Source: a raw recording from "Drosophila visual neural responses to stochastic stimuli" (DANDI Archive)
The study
The authors image neurons of the motion-detection circuit in the optic lobe of living Drosophila during visual stimulation. They alter ion channel expression in single cell types to ask how input timing relates to the speed tuning of the direction-selective T4 and T5 cells.

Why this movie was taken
It is one of many recordings, from a control female with no manipulation listed (Tm3_ArcLD); other flies in the set carry RNAi against the calcium channel cacophony in Tm3. Tm3 neurons, excitatory inputs to T4, carry the voltage indicator ArcLight, which dims slightly on depolarisation. One two-photon fluorescence panel (930 nm), shown in grey. The clip runs 0 to 59.69 s in 195 frames, about 0.31 s apart, each averaging 4 raw frames (2521-3300 of 10060) at the stated 13 Hz; the file's series header says 3 Hz, taken to be an error. Stored frames appear motion-corrected, so black margins and jumps can occur; 3 raw frames with large shifts were moved back. 1 px smoothing, fixed contrast, 2x enlargement; orientation and scale unknown. What stimulus was shown during the clip is not stored; stripes or uniform flicker are probably stray stimulus light. Averaging may hide fast or small voltage signals.

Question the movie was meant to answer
How does the membrane voltage of Tm3 neurons vary over time during visual stimulation in a control fly?

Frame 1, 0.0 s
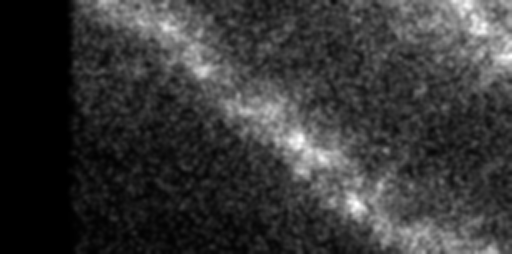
Tm3 neurons carry brightness-increase (ON) signals through the medulla of the fly's optic lobe, and here their membranes are labelled with ArcLight. From other work, light makes photoreceptors release histamine, which hyperpolarises L1. L1 then releases less glutamate, which is inhibitory here, and Tm3 depolarises. This relief from glutamate is not the whole mechanism: GABA receptors also contribute, and ON selectivity is spread over several synapses (PMC6845231). Tm3 arborises in several medulla layers and sends an axon on to the lobula. In layer M10 its cholinergic output synapses excite T4 dendrites, which compare inputs of different timing from neighbouring points in visual space to compute motion direction. How fast Tm3's voltage rises and decays therefore bears on T4's speed tuning. This control fly gives the normal voltage time course, against which flies with less cacophony in Tm3 can be compared.

In this frame, Tm3 arbors form one continuous oblique layer with brighter clumps along it, and part of a second layer enters at the corner. The two bands are probably different medulla layers, though which ones cannot be told. The clumps need not be single columns: Tm3 is multicolumnar, and its M10 processes do not match individual columns (PMC5435463). Tissue between the bands is dim, as expected where only thin axons cross. Brightness here mixes indicator amount, membrane density and voltage, so a bright clump need not be hyperpolarised; only later dimming or brightening of the same arbor could report activity.

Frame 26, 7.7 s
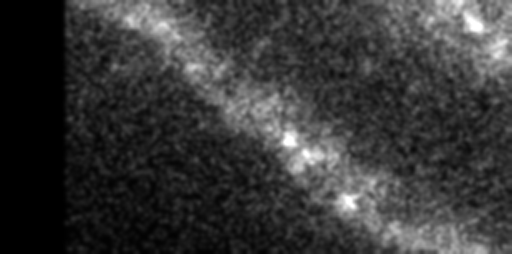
Tm3 arbors show no voltage change that stands out over these 7.7 s. Neither layer dims or brightens as a whole by more than a few percent for long, as a lasting depolarisation or hyperpolarisation shared across columns might have produced. The brightest clumps keep their order and spacing along the layer, which supports reading them as fixed arbors with more labelled membrane. Two look crisper at the end, but they sharpened and blurred several times on the way. Photon noise on unchanging arbors would produce as much flicker, so neither voltage nor tissue movement is needed to explain it.

With the frames of this interval averaged, several thin, roughly parallel strands cross the dim gap between the layers. They are too faint to see reliably in one frame, but they are probably Tm3 neurites or axons running along the columns.

This does not mean the neurons are silent. In other recordings, Tm3 responds to light steps with brief, graded depolarisations, and ArcLight typically reports such signals as changes of only a few percent. Averaging over 0.31 s would shrink them further. If the stimulus was stochastic, neighbouring columns were probably also driven at different moments, leaving little common change across the layer.

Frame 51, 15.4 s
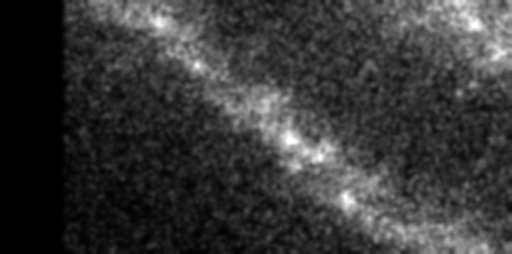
Tm3 membrane voltage again shows no lasting shift that can be read from these arbors. The main layer's mean stays within about 1% of the first interval's, and the main clumps keep their places, so no sustained depolarisation, which would dim ArcLight, is evident across columns.

One bright arbor in the main layer fades and spreads at about 12.9 s, then becomes compact again by 14.2 s. The main layer is also about 5% dimmer in that one frame. A brief shared depolarisation would dim ArcLight this way, but dips of nearly that size recur by chance from frame to frame, and photon noise alone redraws small outlines this much. Two spots toward the layer's upper end stand out only at 15.4 s, too briefly to count as hyperpolarisation of those arbors.

The second layer is about 2 to 3% dimmer than at the start, so slow bleaching or a small drift is possible, but there is no marked loss of indicator. Tm3 could still be following light changes with small, graded swings around a stable mean voltage, but testing that needs each arbor's trace aligned to the stimulus.

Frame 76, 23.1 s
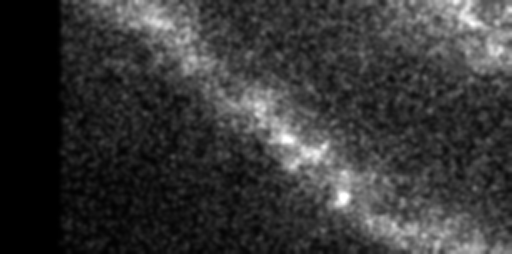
Tm3 voltage still shows no sustained change across the layer as a whole, whose mean stays within about 1% of its starting level. The two spots toward the upper end of the main layer, prominent at 15.4 s, are no longer distinct. Their loss supports reading them as brief fluctuations rather than a maintained hyperpolarisation.

A slower local change has begun. The brightest clump averages about 5% dimmer than in the first interval, while its forked neighbour is about 5% brighter and membrane just beside the lower clump brightens too, becoming a faint steep branch in the average over this interval. Opposite changes in adjoining membrane, with the layer mean nearly steady, favour a slow drift in depth over a lasting depolarisation. The quick softening of the lower clump at 17.8 s and its return by 21.8 to 23.1 s are within photon noise.

Connectome work elsewhere finds that Tm3 cells span several columns and that their M10 processes do not match individual columns (PMC5435463). That fits a continuous layer. If arbors do overlap here, one patch could mix several cells' voltages and further blunt small, differently timed responses.

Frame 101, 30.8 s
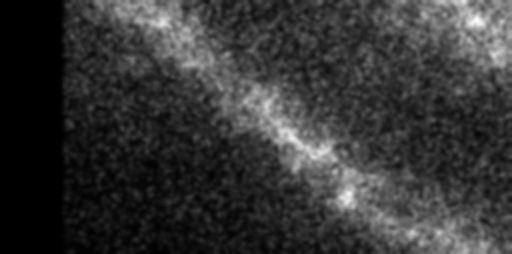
Tm3 arbors lose their clumpy detail together at 25.2 to 25.5 s and are sharp again by 25.8 s, with the same order and spacing. The main layer's total signal falls by only about 1%. A shared depolarisation should dim the arbors in place; here the contrast falls while the light is kept. The image margin is smeared about threefold in those frames too, so the averaged raw frames were aligned differently. That misalignment is enough to explain the blur. What upset it, whether brain movement or something else, is not shown.

The slow redistribution continues. The brightest clump now averages about 12% below its first-interval level and is no brighter than its forked neighbour, which has gained about 5%. No lasting shift in Tm3's mean voltage is evident, so slow drift in depth remains likelier than depolarisation of one arbor. The merging of the two clumps into a strip at 30.8 s and the softening of the lower clump at 29.5 s are within photon noise.

A faint thread leaves the main layer toward the second at 29.5 and 30.8 s. Averaged frames show several such strands crossing the gap at constant places, so neurites do run between the layers, though one frame barely shows them.

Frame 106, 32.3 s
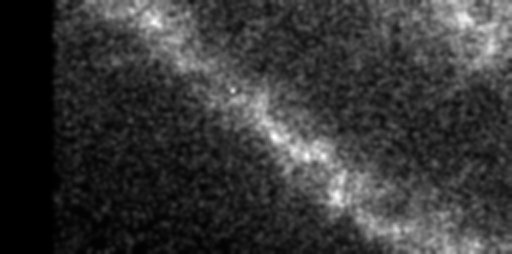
Tm3 arbors again show no change in membrane voltage that separates from frame-to-frame fluctuation. The lower clump shows a short branch toward the brightest part of the layer at 31.1 s, seems to lose it at 31.4 s and shows it again at 32.3 s. The branch itself is real, because it persists when these frames are averaged and has grown brighter since the first seconds. Its coming and going is no more than photon noise would give. It is probably a fixed neurite slowly coming into focus. If it belongs to a different Tm3 cell from the clump, its own voltage could contribute, but a swing of a few percent would hardly make it appear and vanish.

The strip formed at 30.8 s separates into the brightest clump and its forked neighbour by 31.7 to 32.0 s, again without any need for the arbors to change. At 32.3 s both layers jump together with the image margin and keep their distance from it. The tissue therefore hardly moved within the scanned field, and the jump came from the alignment of the recording.

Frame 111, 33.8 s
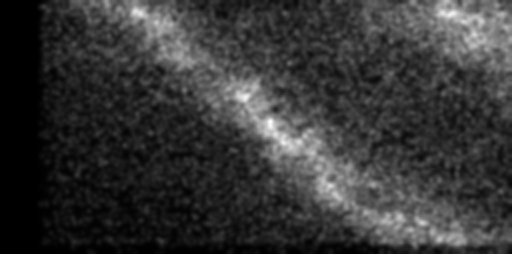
Tm3 arbors are blurred together here by misaligned averaging, and no separate voltage response can be read. Until 33.2 s, the brightest clump, its forked neighbour and the lower clump keep their order, and the lower one's brightening at 32.6 s does not last. At 33.5 s, labelled membrane loses its clumpy detail along the main layer, as at 25.5 s, while the layer's total signal is about 3% above its usual level. That is the wrong direction for a shared depolarisation, which should dim ArcLight. The image margin is smeared four- to fivefold in the same frame.

At 33.8 s the margin is still smeared about fourfold, so the lower clump's drawn-out, dimmer look belongs to the same event. A new depth or a local depolarisation is not needed to explain it. By then the brightest clump is distinct again and a patch just above it along the layer stands out. Both layers also jump with the image margin and keep their distance from it, so this displacement was imposed by alignment rather than by tissue travel. Comparing an arbor's brightness across 33.5 s therefore risks mistaking misplaced membrane for changed voltage.

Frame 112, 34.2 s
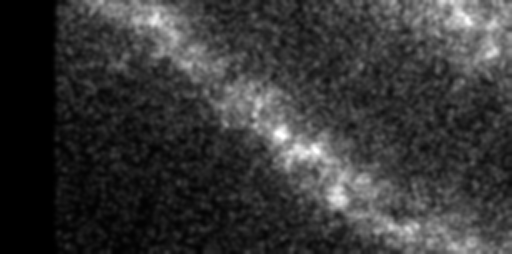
Tm3 arbors regain their earlier arrangement within this single 0.31 s step, as the blurred frames give way to well-aligned ones. The lower clump is compact and bright again, and the forked neighbour stands apart from the brightest clump. Spots in the second layer sharpen at the same time, and the image margin is sharp once more. The recovery in both layers together with the margin shows that the arbors themselves need not have changed, either in depth or in voltage.

Repolarisation would brighten ArcLight by a few percent in place; it would not redraw neurite outlines in both layers, and the main layer's total signal is close to its usual level. Meanwhile, the patch above the brightest clump breaks into faint points, so it was probably noise rather than a maintained hyperpolarisation. Both layers again jump with the margin and keep their distance from it, so the tissue stayed nearly still within the scanned field. Any Tm3 voltage response here remains hidden beneath noise.

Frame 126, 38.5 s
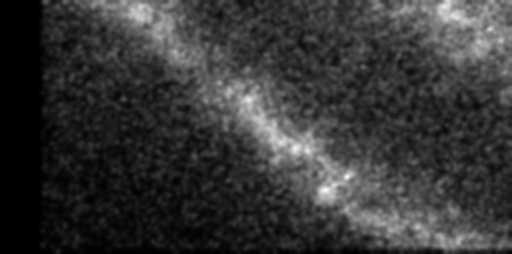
Tm3 arbors keep one underlying arrangement through this interval, with no sustained voltage change evident across them. The lower clump seems to show a short branch at 34.8 and 35.7 s, to be almost a lone compact spot at 36.3 s, then to have the branch again at 37.8 s. Averaging these frames leaves a compact clump with a fainter steep branch above it, so the neurite is fixed and its flicker is within photon noise; growth and retraction would hardly repeat this fast. The bright point at its end at 38.5 s appears in one frame and cannot be called a structure.

The main clumps soften together at 36.9 s and are brighter again by 37.8 s. A brief shared depolarisation would dim ArcLight in this direction, but the layer dims by less than 2%, which is ordinary frame-to-frame fluctuation. By 38.5 s the brightest clump and its forked neighbour merge into a strip in a frame whose image margin is smeared, so misaligned averaging explains that.

The forked neighbour is now on average about 8% brighter than the clump that led at the start. The slow redistribution of membrane signal continues, probably through drift in depth, and could mimic a slow voltage change in a single arbor's trace.

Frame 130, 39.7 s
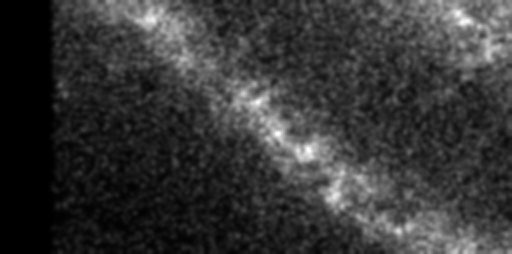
Tm3 arbors look soft and then sharp within about a second, mostly because the softer frames were averaged from misaligned raw frames. At 38.5, 38.8 and 39.1 s the image margin is smeared two- to threefold; by 39.4 s it is sharp, and the merged strip resolves into the forked arbor and the clump that was brightest earlier. In the blurred frames the lower clump is dimmer and its bright-tipped branch is gone. Both layers and the margin move by the same amounts, so the tissue kept its place in the scanned field.

At 39.7 s, when the arbors look crisp, the main layer is about 5% dimmer than usual for that one frame and the second layer about 4 to 5% dimmer, while the gap between them barely changes. A brief depolarisation shared across columns would dim ArcLight in this way. One frame near the edge of the usual fluctuation is weak evidence, however, and without the stimulus it cannot be told from noise or a small depth shift.

The lower clump is drawn out at 39.7 s along a steep line, close to the branch seen in averaged frames.

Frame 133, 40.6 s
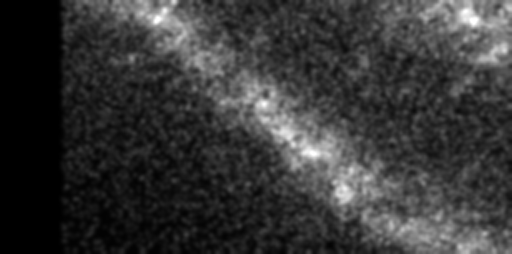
Tm3 arbors next to each other briefly change in opposite directions, but photon noise explains this at least as well as voltage. At 40.0 s the lower clump tightens into a very bright point, about 15% brighter than one frame earlier, while the forked arbor up the layer softens by about 5%. Because ArcLight dims on depolarisation, this could in principle mean one arbor hyperpolarising as its neighbour depolarises, as might happen if different columns saw different light. The point, however, becomes a short, steep rod at 40.3 s and a broader, dimmer patch at 40.6 s. Noise on an unchanging arbor gives local swings and redrawn outlines of this size.

The rod lies along the same steep line as the branch that averaged frames show above this clump, so a real, fixed process probably underlies it. By 40.6 s the brightest membrane is the flattened streak of the forked arbor, now ahead of the clump that led at the start, and nearly continuous with the membrane above it. The whole layer is about 3% brighter in that frame. No lasting change in Tm3's mean voltage is evident.

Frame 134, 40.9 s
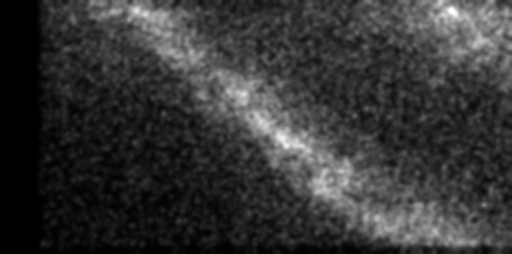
Tm3 arbors jump sideways with the image margin in this step but keep their distance from it, so alignment of the recording moved them rather than the brain. No voltage response can be separated here: the main layer's total signal is within about 2% of its usual level, and the order of clumps along it is kept. The margin is also about twice as smeared as usual, so some blurring is expected.

Within this step the lower clump loses its compact core and spreads into a broader, dimmer patch with fork-like detail, while the forked arbor's flattened streak turns to run along the layer. In the second layer the main spot remains but the streak beside it fades. Depolarised Tm3 membrane would dim ArcLight in place; it would not redistribute signal among neurites in both layers, although a small dimming could be hidden in the lower patch. The fork-like detail could be several fine branches, but averaging misaligned views of one neurite, or photon noise, would look the same.

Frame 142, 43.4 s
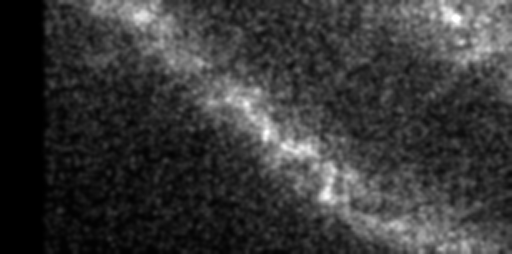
Tm3 arbors return to their usual arrangement after the jump at 40.9 s, with no sustained voltage change evident in either layer. The lower clump regains its compact core by 41.2 s, so its dimming at 40.9 s was not a lasting depolarisation. At 41.5 s clumpy detail is lost along the whole main layer, one of the strongest blurs so far, and the image margin is smeared about fourfold. The main layer's total signal falls by less than 2%, so misaligned averaging rather than depolarisation explains it, and detail is back by 41.8 s.

The lower clump is a tight point at 42.2 s and a steep rod at 42.5 and 43.4 s. Averaged over this interval, it is a compact core joined to a second bright patch along that steep line, and the second patch is brighter relative to the core than at the start of the clip. A real, fixed process is therefore probably coming into focus, while its quick changes of outline are within photon noise.

The forked arbor also changes outline repeatedly while keeping its place in the layer. Small ArcLight changes in any one arbor would be hard to separate from this noise.

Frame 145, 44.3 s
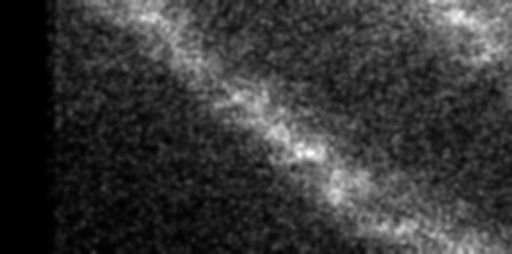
Tm3 arbors next to each other again appear to change in opposite directions, this time reversing the pattern at 40.0 s, and photon noise remains a sufficient cause. The lower clump's steep rod fades at 43.7 s, shrinks to a bright point at 44.0 s and spreads into a dimmer patch at 44.3 s, while the forked arbor's streak just above it along the layer gains a bright core. Read as ArcLight voltage, this would mean one arbor depolarising as its neighbour hyperpolarises, which different light in neighbouring columns could produce. Yet the changes are no larger than an unchanging arbor would show through noise, and two such episodes in opposite senses suggest no fixed relation. At 44.3 s both layers also shift with the image margin, keeping their distance from it.

No sustained change in Tm3's mean voltage is evident in either layer. The slow fading of the clump that led at the start and the persistence of the forked arbor continue, as expected if this part of the layer is drifting slowly in depth.

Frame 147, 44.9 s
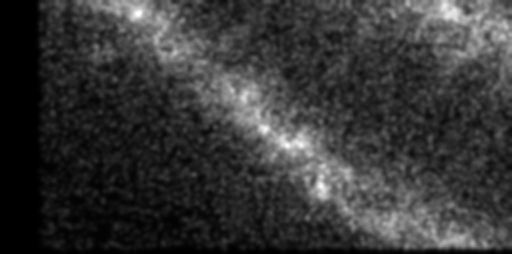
Tm3 arbors pass through another brief blur and recover by the next frame, again through misaligned averaging rather than a voltage response. At 44.6 s the streak loses its bright core and membrane signal smooths along the main layer, while the layer's total signal falls by only about 1%. The image margin is smeared about fivefold there, as expected when several positions are averaged together. By 44.9 s the streak is a pair of joined bright points with a separate point just above it, where the clump that led at the start lies, and the lower clump is compact again. Both layers jump with the margin and keep their distance from it.

The lower clump and streak are now bright together, so their opposite changes at 44.3 s were not a fixed relation between the two arbors, and photon noise is enough to explain them. A spot near the layer's upper end also brightens, but one frame cannot show that this arbor hyperpolarised.

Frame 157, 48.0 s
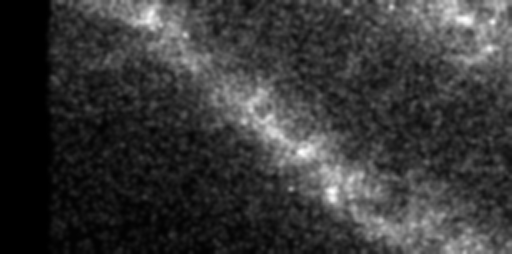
Tm3 membrane voltage again shows no sustained shift in either layer, while individual arbors keep fluctuating around the same arrangement. The point just above the streak brightens at 45.5 s along with the streak's core, then loses its distinct peak by 45.8 s as the streak flattens. ArcLight, whose response has components of roughly 10 to 100 ms in cultured cells (PMC4242678), could follow a change that fast. But losing a peak this prominent would probably need a much larger depolarisation than Tm3's usual graded responses, and photon noise alone makes and breaks such peaks.

The lower clump tightens to a point at 46.5 s, lengthens at 47.1 s and is compact again at 48.0 s. Averaged over the interval it is a core with a second bright patch above it, so these quick changes are probably noise on one fixed neurite. The spot near the layer's upper end, which I noted at 44.9 s, weakens and returns more than once, which favours a fixed patch of membrane over a maintained hyperpolarisation. The loop-like strand above the streak at 48.0 s appears in a single frame and is also within noise.

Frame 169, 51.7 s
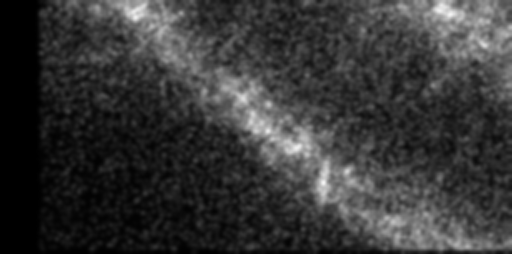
Tm3 arbors dim together for one frame at 48.3 s, the strongest dimming so far. The middle of the main layer loses about 8% of its light, including the earlier leading clump, the forked arbor and the lower clump, and is back to about its usual brightness by 48.6 s apart from the lower clump. The second layer hardly changes and the gap falls only slightly. Unlike the earlier blurs, the image margin is sharp and the light is lost rather than spread. A brief depolarisation shared across these arbors would look like this, and so would a short slip in depth. From cultured-cell calibration, where 100 mV dims ArcLight by 30 to 40% (PMC4242678), it would need roughly 20 to 25 mV averaged over the frame, large for Tm3. One unrepeated event without a stimulus record cannot decide.

Neither layer shows a sustained voltage change. The lower clump is dim and drawn out at 48.6 s, joined to a branch at 49.2 s, rod-like at 49.8 s and a thin, steep rod at 51.7 s. The steep process is real, since it stands out in the interval's average, but its changing outline is within photon noise. By 51.7 s both layers have shifted with the image margin, as alignment would produce. The loop-like end at 48.0 s is gone by 48.6 s, as a noise feature would be.

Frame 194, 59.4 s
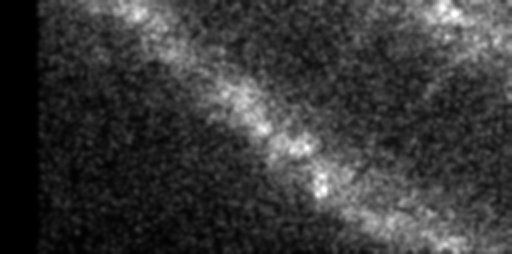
Tm3 arbors end this interval with the main layer's mean only about 2% below its starting level, so no sustained voltage change shared across it is evident. The second layer has lost about 6%, which could be slow bleaching or depth drift; a small lasting depolarisation would look the same. Within the main layer the light has been redistributed. The clump that led at the start is down about a quarter and the lower clump about 15%, while the forked arbor and membrane beside both are brighter by 5 to 20%. A maintained depolarisation large enough to dim one arbor that much is implausible, and its neighbours brighten, so a slow drift in depth or tilt is likelier.

The blurs at 52.3 and 58.5 s come with a smeared image margin and fit misaligned averaging. The lower clump's rod becomes a point at 52.9 s, and two stacked points at 59.4 s. In averaged frames it is a core with a second bright patch along the same steep line, so a beaded process or two neighbouring branches probably lie there; the quick changes are noise.

The faint strand leaving the second layer at 59.4 s matches one of several parallel strands in averaged frames, probably Tm3 neurites crossing between layers.

Any small, stimulus-locked responses would need stimulus-aligned traces averaged over many repeats.

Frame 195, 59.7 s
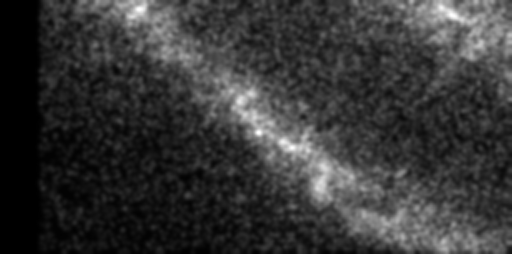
Tm3 arbors change outline once more in the clip's last 0.31 s step. The main layer is about 4% dimmer than one frame earlier, which is within the usual frame-to-frame fluctuation, so no shared voltage response can be claimed. The lower clump's two stacked points soften into a broader, dimmer patch. Depolarisation could add to that dimming, but photon noise on an unchanging arbor gives changes of this size, and the clip ends before any recovery could be seen.

The forked arbor's streak meanwhile narrows and is nearly continuous with the membrane above it, and the main spot in the second layer thins into a short oblique line. The image margin hardly moves and stays sharp, so alignment did not cause these changes and noise is likeliest. Two lobes remain faintly visible within the lower patch, as in averaged frames, which supports a beaded process or paired branches. The strand between layers persists as a faint trace, in line with the crossing neurites seen in the averages.

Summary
Tm3 neurons carry brightness-increase signals through the medulla to T4. From other work, light reduces inhibitory glutamate release from L1, and Tm3 depolarises, with GABA receptors also contributing (PMC6845231). Tm3's cholinergic outputs excite T4, so the timing of Tm3's voltage should influence T4's speed tuning. ArcLight dims when Tm3 depolarises.

Tm3 arbors formed one continuous, clumped layer and part of a second, probably different medulla layers, with thin parallel strands crossing between them in averaged frames. The main layer's mean brightness fell by only about 2% over 59.7 s and the second layer's by about 6%. Within the main layer, light was slowly redistributed: the clump brightest at the start lost about a quarter of its signal and the lower clump about 15%, while adjoining membrane gained 5 to 20%. Slow drift in depth explains this better than voltage.

Clumpy detail blurred briefly at 25.5, 33.5, 41.5, 44.6 and 52.3 s, each time with a smeared image margin and little loss of light, so averaging of misaligned frames is the likely cause. Sideways jumps followed the margin almost exactly, so the tissue itself stayed nearly still in the scanned field. The rapid changes of outline in single arbors are no larger than photon noise on a fixed arbor would give. The strongest real dimming was about 8% in the middle of the main layer for one frame at 48.3 s.

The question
The movie answers this only in small part. Tm3 showed no large, lasting voltage change shared across its main layer: a 3% dimming held for 5 s would have stood out clearly, and none occurred. This supports a roughly stable mean voltage, though slower drifts of a few percent cannot be told from bleaching or depth.

How voltage varied with the stimulus cannot be told. The main layer's mean fluctuates by about 1.5% from frame to frame beyond photon noise, within ArcLight's range, but without regular timing, and depth jitter or laser changes could do the same. The dimming at 48.3 s has the sign of a brief shared depolarisation, yet it happened once and the stimulus is not stored. The opposite changes of neighbouring arbors at 40.0 and 44.3 s are within noise. An absent visible response does not mean Tm3 was silent, and one control clip cannot show what cacophony does.

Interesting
1. Averaged frames show a steep process rising from Tm3's lower clump, ending in a second bright patch that grew clearer through the minute. I am fairly sure that it is a fixed structure slowly coming into focus, but not of its identity. It could be a beaded neurite or paired branches, perhaps with presynaptic swellings. A high-resolution z-stack with sparse Tm3 labelling and a presynaptic marker would test this.

2. Tm3 membrane is continuous between clumps, so arbors may overlap and share visual input. Connectome work finds Tm3 multicolumnar, with M10 processes that do not match single columns (PMC5435463), which makes overlap plausible, but this movie alone gives low confidence. Labelling single Tm3 cells in different colours and mapping their receptive fields would test it.

3. Much of Tm3's main layer dimmed for one frame at 48.3 s, while the second layer did not. It might be a shared depolarisation, for instance to a full-field brightening, or a slip in depth. My confidence in either is low. Imaging ArcLight with a voltage-insensitive reference fluorophore, and storing the stimulus time, would separate them.

